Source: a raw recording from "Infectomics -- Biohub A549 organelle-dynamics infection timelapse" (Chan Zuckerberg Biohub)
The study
The archive films live A549 human lung adenocarcinoma cells carrying fluorescent reporters, uninfected or infected with Zika or dengue virus, by combined label-free and light-sheet microscopy. With this marker there are 45 dengue fields (five wells) and 9 uninfected control fields (one well).

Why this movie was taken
It is one field of that systematic collection, not chosen for what it shows, and may be uneventful. Cells received dengue virus at MOI 5. Left: fluorescence, green = G3BP1, a cytosolic protein that gathers in stress granules; magenta = pAL40, a viral infection reporter. The record does not explain pAL40; from general knowledge, such flavivirus sensors are anchored in the endoplasmic reticulum and move into the nucleus if cut by the viral protease. Right: label-free phase of the same field, one plane. 67 frames, 30 min apart, 5 to 38 h after infection (taking the archive's 'hours post perturbation' as the first frame); 0.227 µm per pixel. Fluorescence is a projection that may not span the cells' whole depth, shown with fixed contrast and gamma 0.7; bright parts can saturate. Bleaching, drift and focus are uncorrected. Fields of one well can overlap.

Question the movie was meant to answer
Do the distribution of G3BP1, the infection reporter's location and cell shape change over this period, and if so when and in which cells?

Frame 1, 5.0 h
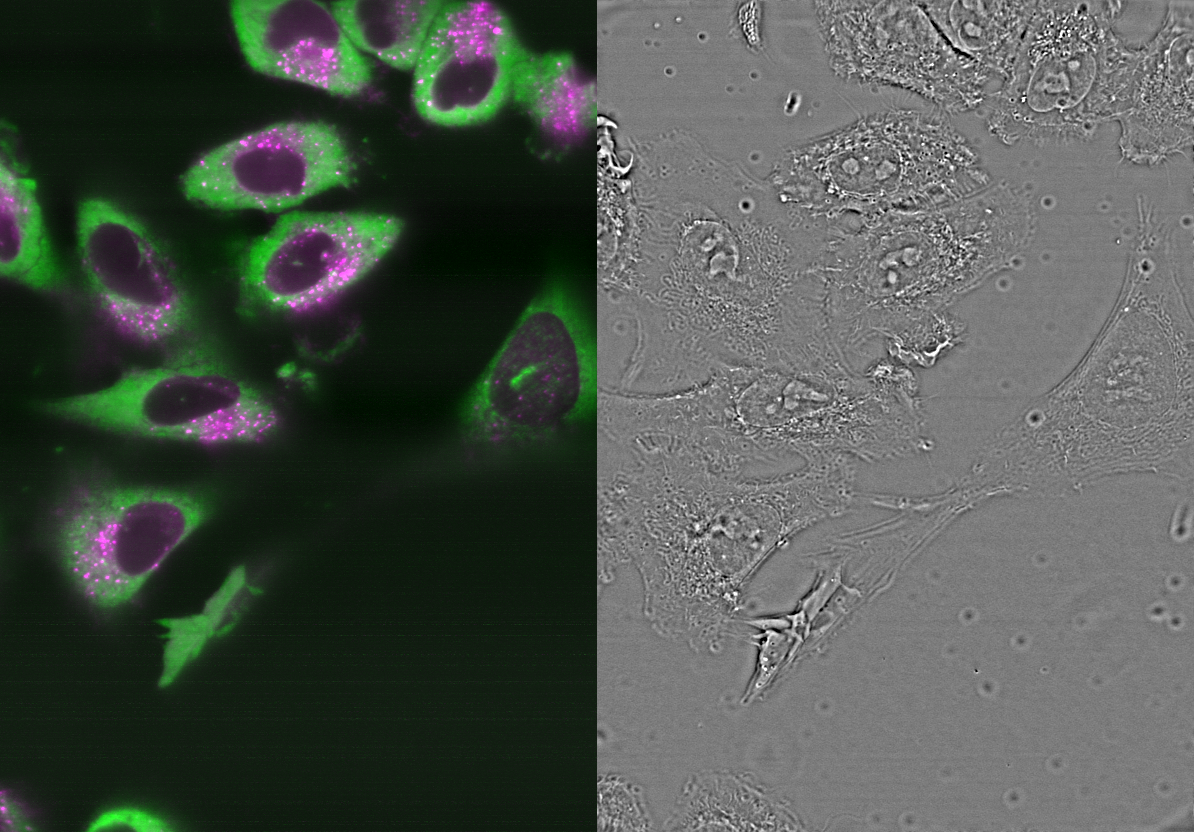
These A549 lung epithelial cells are still at rest with respect to both reporters, with no visible sign that dengue has taken hold 5 h after it was added. G3BP1, an RNA-binding protein, normally stays dissolved in the cytosol. When translation initiation stalls, for example after PKR senses double-stranded RNA, it condenses with untranslated mRNA into stress granules. Here it fills the cytoplasm smoothly, is excluded from nuclei and forms no clear granules. The thin G3BP1 streaks across a few nuclei are probably cytoplasm in folds of the nuclear envelope.

pAL40 sits mostly in puncta clustered on one side of the nucleus, with only a faint nuclear signal. If it is an ER-anchored protease sensor, most of it is uncut. The puncta look less like an ER network than like Golgi, lysosomes or reporter aggregates, so they should not be read as viral replication sites.

Most cells are well spread, with distinct nucleoli in phase; one narrow, angular, refractile G3BP1-positive body lies among them, possibly a retracted or dying cell. Dengue must enter, translate its polyprotein and build replication sites on ER membranes. The experiment asks whether viral protease then sends pAL40 into nuclei, and whether cells assemble stress granules or, as reported for flaviviruses, largely fail to.

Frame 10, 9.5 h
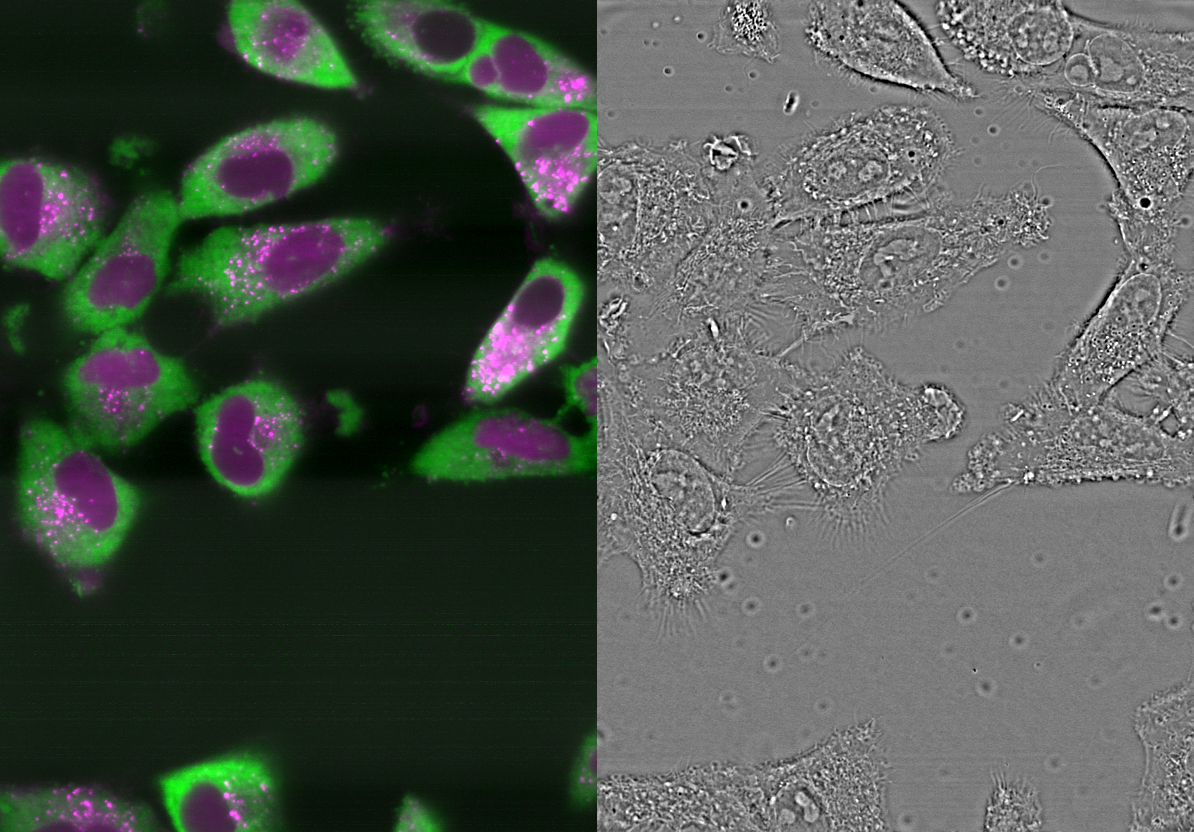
Dengue protease is probably starting to cut the sensor: pAL40 rises in many nuclei from about 8 h, unevenly, while most cells keep their perinuclear puncta. The central spindle-shaped cell does this without dividing, its nuclear signal roughly doubling between 5 and 9.5 h, so mitosis cannot explain its gain, while the cell just above it has barely changed. An elongated cell packed with puncta still has a comparatively dim nucleus. Nuclei in uninfected control fields stay dim, which argues against reporter expression or nuclear turnover alone, and a related ER-anchored sensor also began entering nuclei about 8 h after dengue infection [PMC9640912].

Cell division continues in two places. At 9 h one cell is in late mitosis, its chromosomes in two separated rows and retraction fibres holding it down, and by 9.5 h two interphase-like daughters occupy its place. The large flat cell divides as well: at 8.5 h its nuclear pAL40 has mixed through a narrowed body on retraction fibres, and by 9 h two cells with small re-forming nuclei lie there. Nuclear pAL40 in these daughters is weaker evidence for cleavage, because the nuclear envelope opened.

G3BP1 stays diffuse; its transient patches at cell margins match ruffles in phase, not stress granules. The refractile body I called possibly dying was more likely the anucleate tip of a long process from the large flat cell. It disappears between 8.5 and 9 h as that cell draws in to divide, leaving a thin fibre behind.

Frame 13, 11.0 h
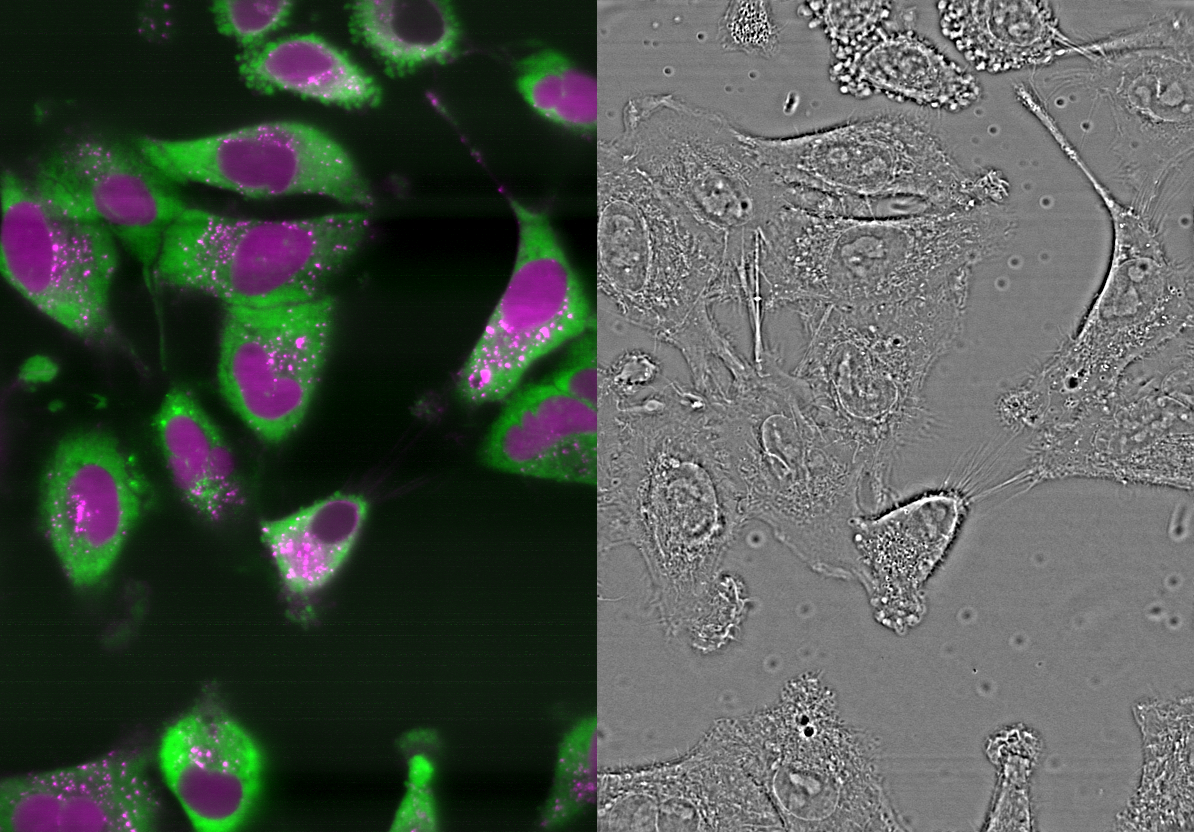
Nuclear pAL40 keeps rising in several cells that do not divide, which strengthens the case for sensor cleavage by dengue protease without proving it. The cell with a two-lobed nucleus and the puncta-rich cell stretching away from the upper group both gain nuclear signal while keeping puncta. The brightest punctate cell still has a dim nucleus, so puncta load does not predict nuclear signal.

That dim-nucleus cell crawls out of its cluster into open space, ruffling in front, with puncta ahead of the nucleus and retraction fibres behind by 11 h. It is evidently still motile and healthy enough to migrate.

A third cell divides: it rounds up by 10 h with pAL40 spread through it, then yields two blebbing daughters with re-formed nuclei. Blebbing here fits mitotic exit rather than death.

G3BP1 stays diffuse and concentrates mainly in ruffles. A few bright dots at the edge of one narrowing cell at 11 h could be granules or retracting margin; one frame cannot decide.

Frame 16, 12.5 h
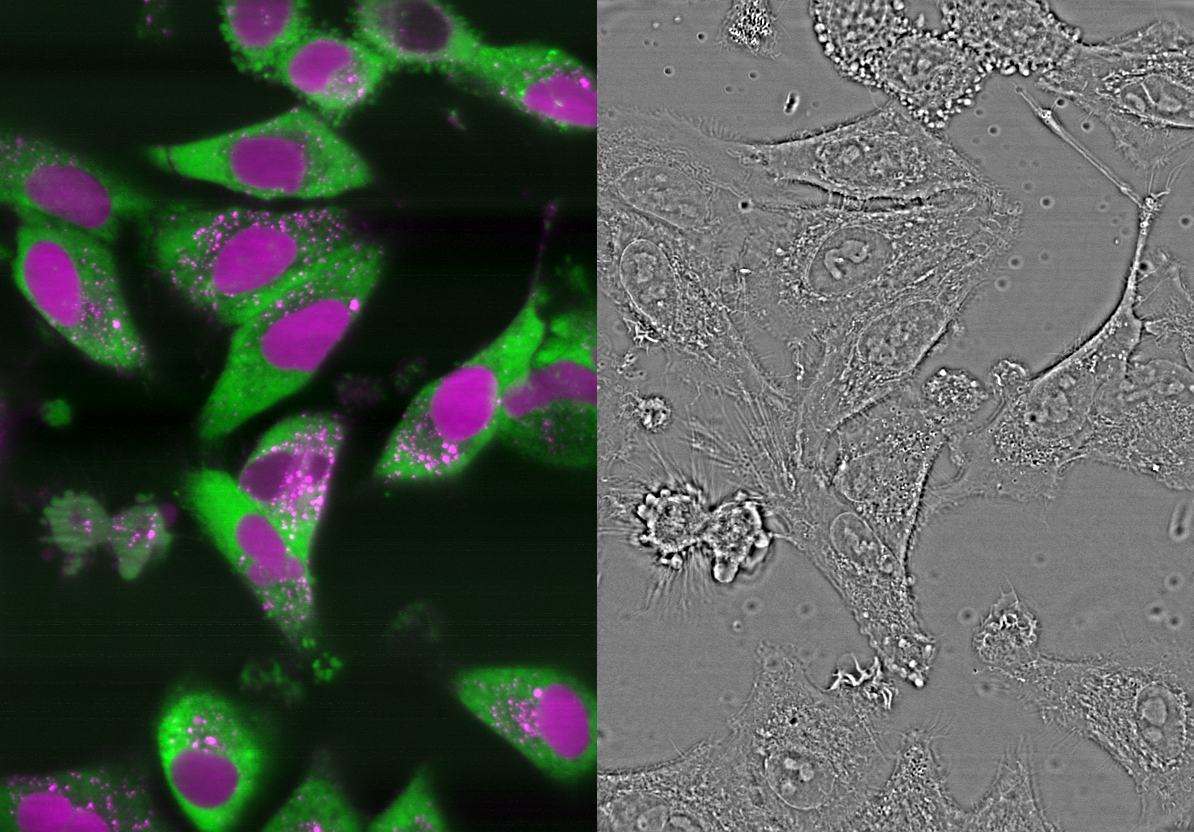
Nuclear pAL40 keeps accumulating in cells that do not divide, as sensor cleavage predicts. The elongated cell's nucleus brightens as its body shortens. The formerly two-lobed nucleus also brightens while becoming oval, and few puncta remain around it, which could mean uncut sensor is being used up or has left the imaged depth. The motile cell turns back and settles against its neighbour, its nucleus still dim despite abundant puncta.

Another cell divides: by 12 h its nuclear pAL40 has dispersed, implying envelope breakdown, and at 12.5 h it is two blebbing lobes held by retraction fibres, in cytokinesis. Infection has not visibly stopped the cycle here.

The G3BP1 dots in the narrowing cell persist at 11.5 h, weaken by 12 h and are gone at 12.5 h. They may be short-lived granules or folded margin; no lasting stress-granule response follows.

The upper cells remain covered in blebs 1.5 h on, so mitotic exit alone probably does not explain their blebbing, as I had suggested.

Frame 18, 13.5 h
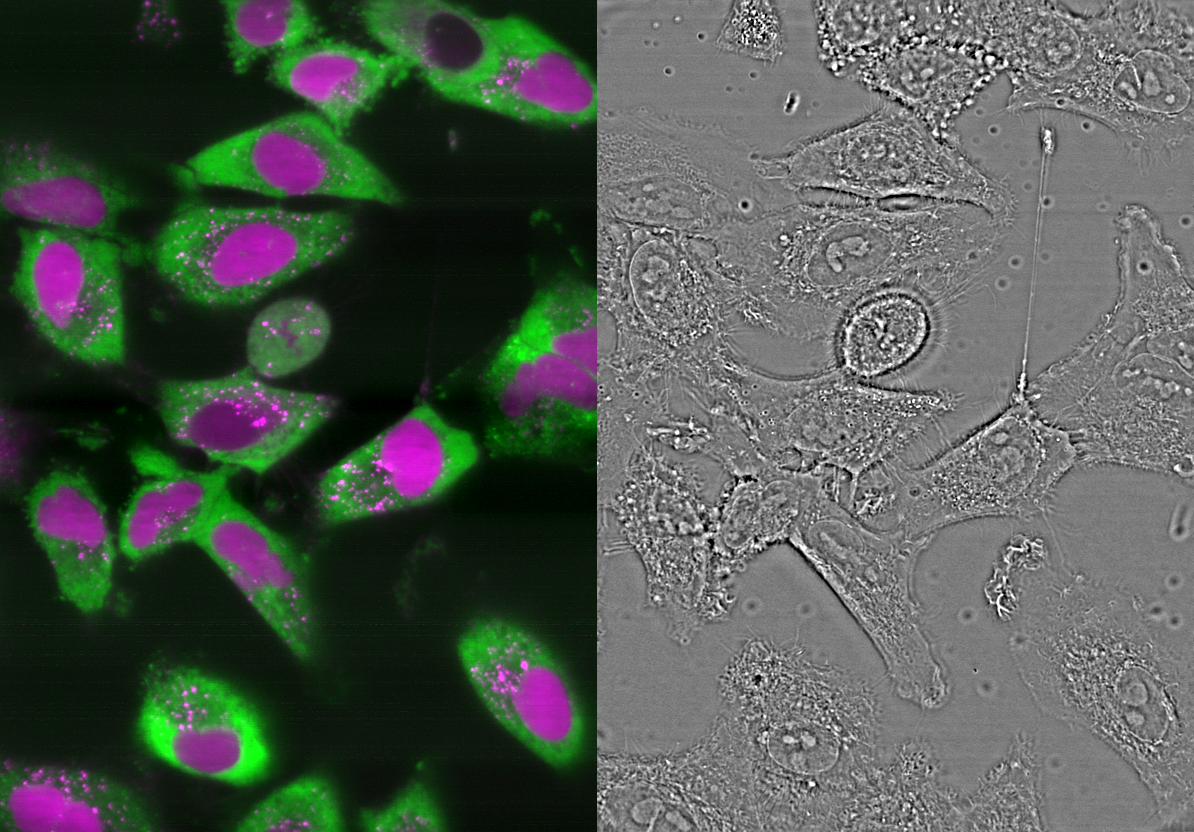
Dengue exposure has still not stopped cells from dividing, even one with a strong nuclear sensor signal. The few-puncta cell whose oval nucleus had brightened keeps that nucleus at 13 h. By 13.5 h it is round and held by retraction fibres, with condensed chromosomes at its centre. Its nuclear pAL40 has mixed with G3BP1 through the cell, as expected once the envelope opens; faint signal remains near the chromosomes.

The previous pair of daughters rebuilds pAL40-filled nuclei by 13 h and spreads by 13.5 h. Such fast recovery suggests a soluble, import-competent pool, though it does not show when cleavage occurred.

The elongated cell withdraws its long process, leaving a thin tether, while its nucleus stays bright. The puncta-rich cell's nucleus remains dim. One blebbing upper cell, also dim in its nucleus, smooths and respreads, so blebbing there is reversible.

G3BP1 turns mottled in a spreading, ruffling cell beside the retracting one; overlap or ruffles could explain this, so I would not call stress granules yet.

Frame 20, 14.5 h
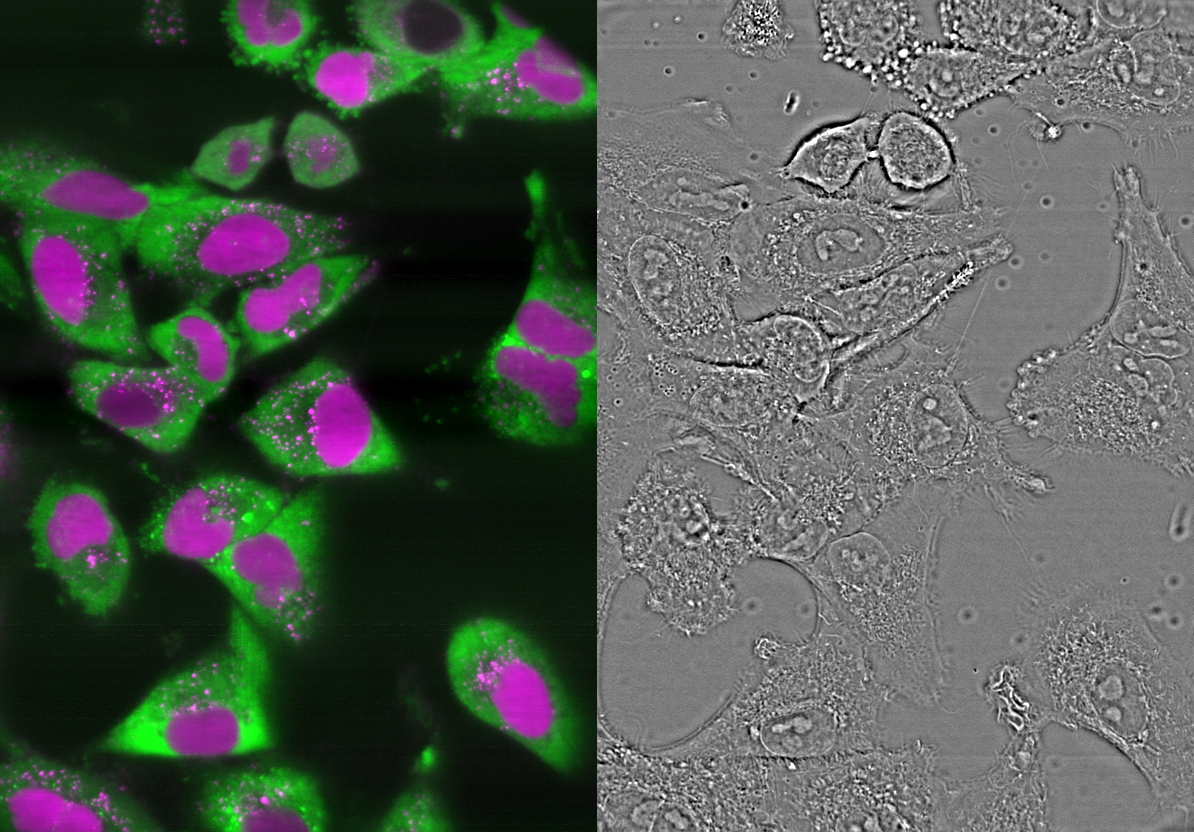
Sensor-positive cells keep dividing and rebuilding their nuclei quickly, so dengue exposure has still not blocked the cycle. The rounded central cell splits by 14 h, and at 14.5 h its daughters have spread, with pAL40 concentrated again in indented nuclei. The spindle-shaped cell above, whose nucleus was bright at 13.5 h, reaches metaphase by 14 h, its chromosome plate excluding both reporters. By 14.5 h it is two cells joined by a narrow bridge, with pAL40 beginning to return to the nuclei, as import through re-formed envelopes would produce.

The puncta-rich neighbour briefly extends a process past the first daughters, then shortens, yet its nucleus stays dim, so little of its sensor seems to be cut. The dim-nucleus upper cell blebs again after smoothing.

G3BP1 forms several bright cytoplasmic patches in one lower cell at 14.5 h. They are stress-granule candidates, but that cell was ruffling at 14 h and they must persist. The earlier mottling at the right now resolves mostly into a bright boundary between adjacent nuclei, which favours overlap.

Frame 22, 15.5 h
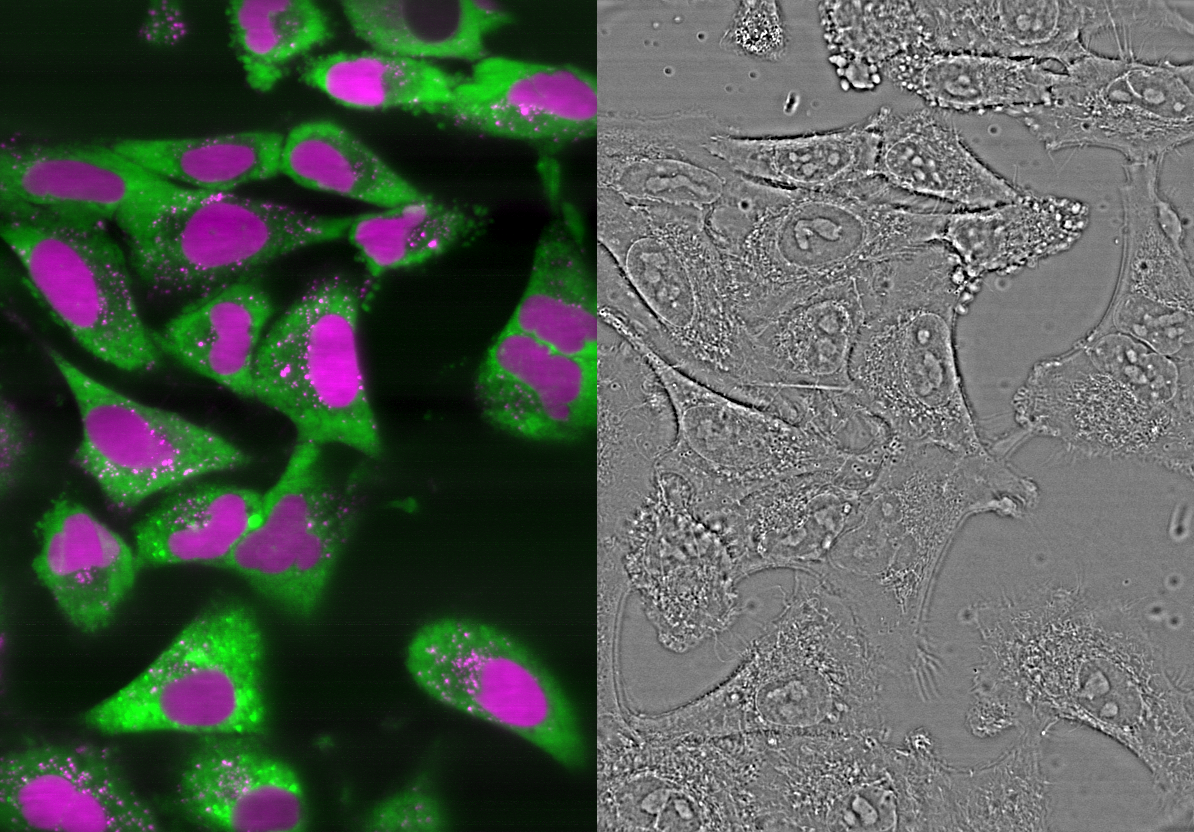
The puncta-rich cell below the first daughters finally gains nuclear pAL40 without dividing, brightening at 15 h and again by 15.5 h while keeping many puncta. That weakens my suggestion that little of its sensor was being cut: its response may simply be later, as asynchronous infection would produce. One upper cell still has a nearly empty nucleus, so the change is not field-wide.

The newest daughters refill their nuclei by 15 h and flatten by 15.5 h, completing mitotic exit. One older daughter instead contracts and blebs at 15 h, having moved away from its sister. It is respreading slightly at 15.5 h with its nucleus still filled, so this need not be death.

G3BP1 changes from fairly smooth to many bright cytoplasmic foci in the triangular lower cell, and gathers into patches in the cell beneath it. The triangular cell shows no obvious ruffling over these foci, making them the best stress-granule candidates yet, if they persist. The single bright spot between neighbouring cells remains ambiguous, possibly overlap.

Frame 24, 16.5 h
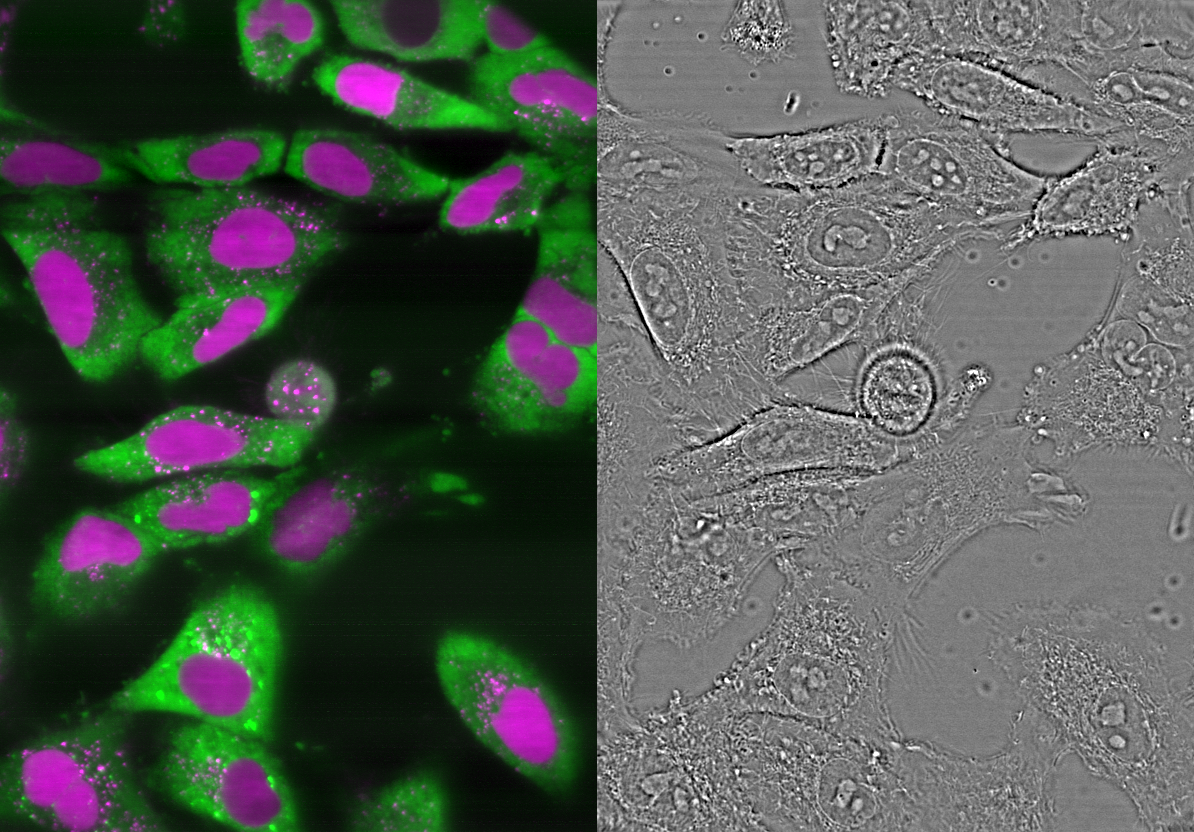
A cell with one of the brightest sensor-filled nuclei now appears to enter mitosis. Between 16 and 16.5 h it rounds up, leaves radiating retraction fibres and loses its nuclear pAL40 compartment, which mixes with G3BP1 as envelope breakdown would allow. Its pAL40 puncta survive, so they are not simply the same pool. No chromosome plate is clear and death remains possible, but the smooth outline and fibres favour division; its dimness may partly reflect limited imaged depth.

The triangular lower cell keeps its G3BP1 foci for a full hour, as does the cell beneath it, strengthening the stress-granule reading. The bright spot between neighbours is probably not overlap, as I had suggested: the cells separate, yet G3BP1 foci remain along one cell's edge. Most cells still hold G3BP1 diffusely.

The blebbing daughter smooths and elongates by 16.5 h with its nucleus filled, confirming recovery. One upper cell's nucleus stays dark.

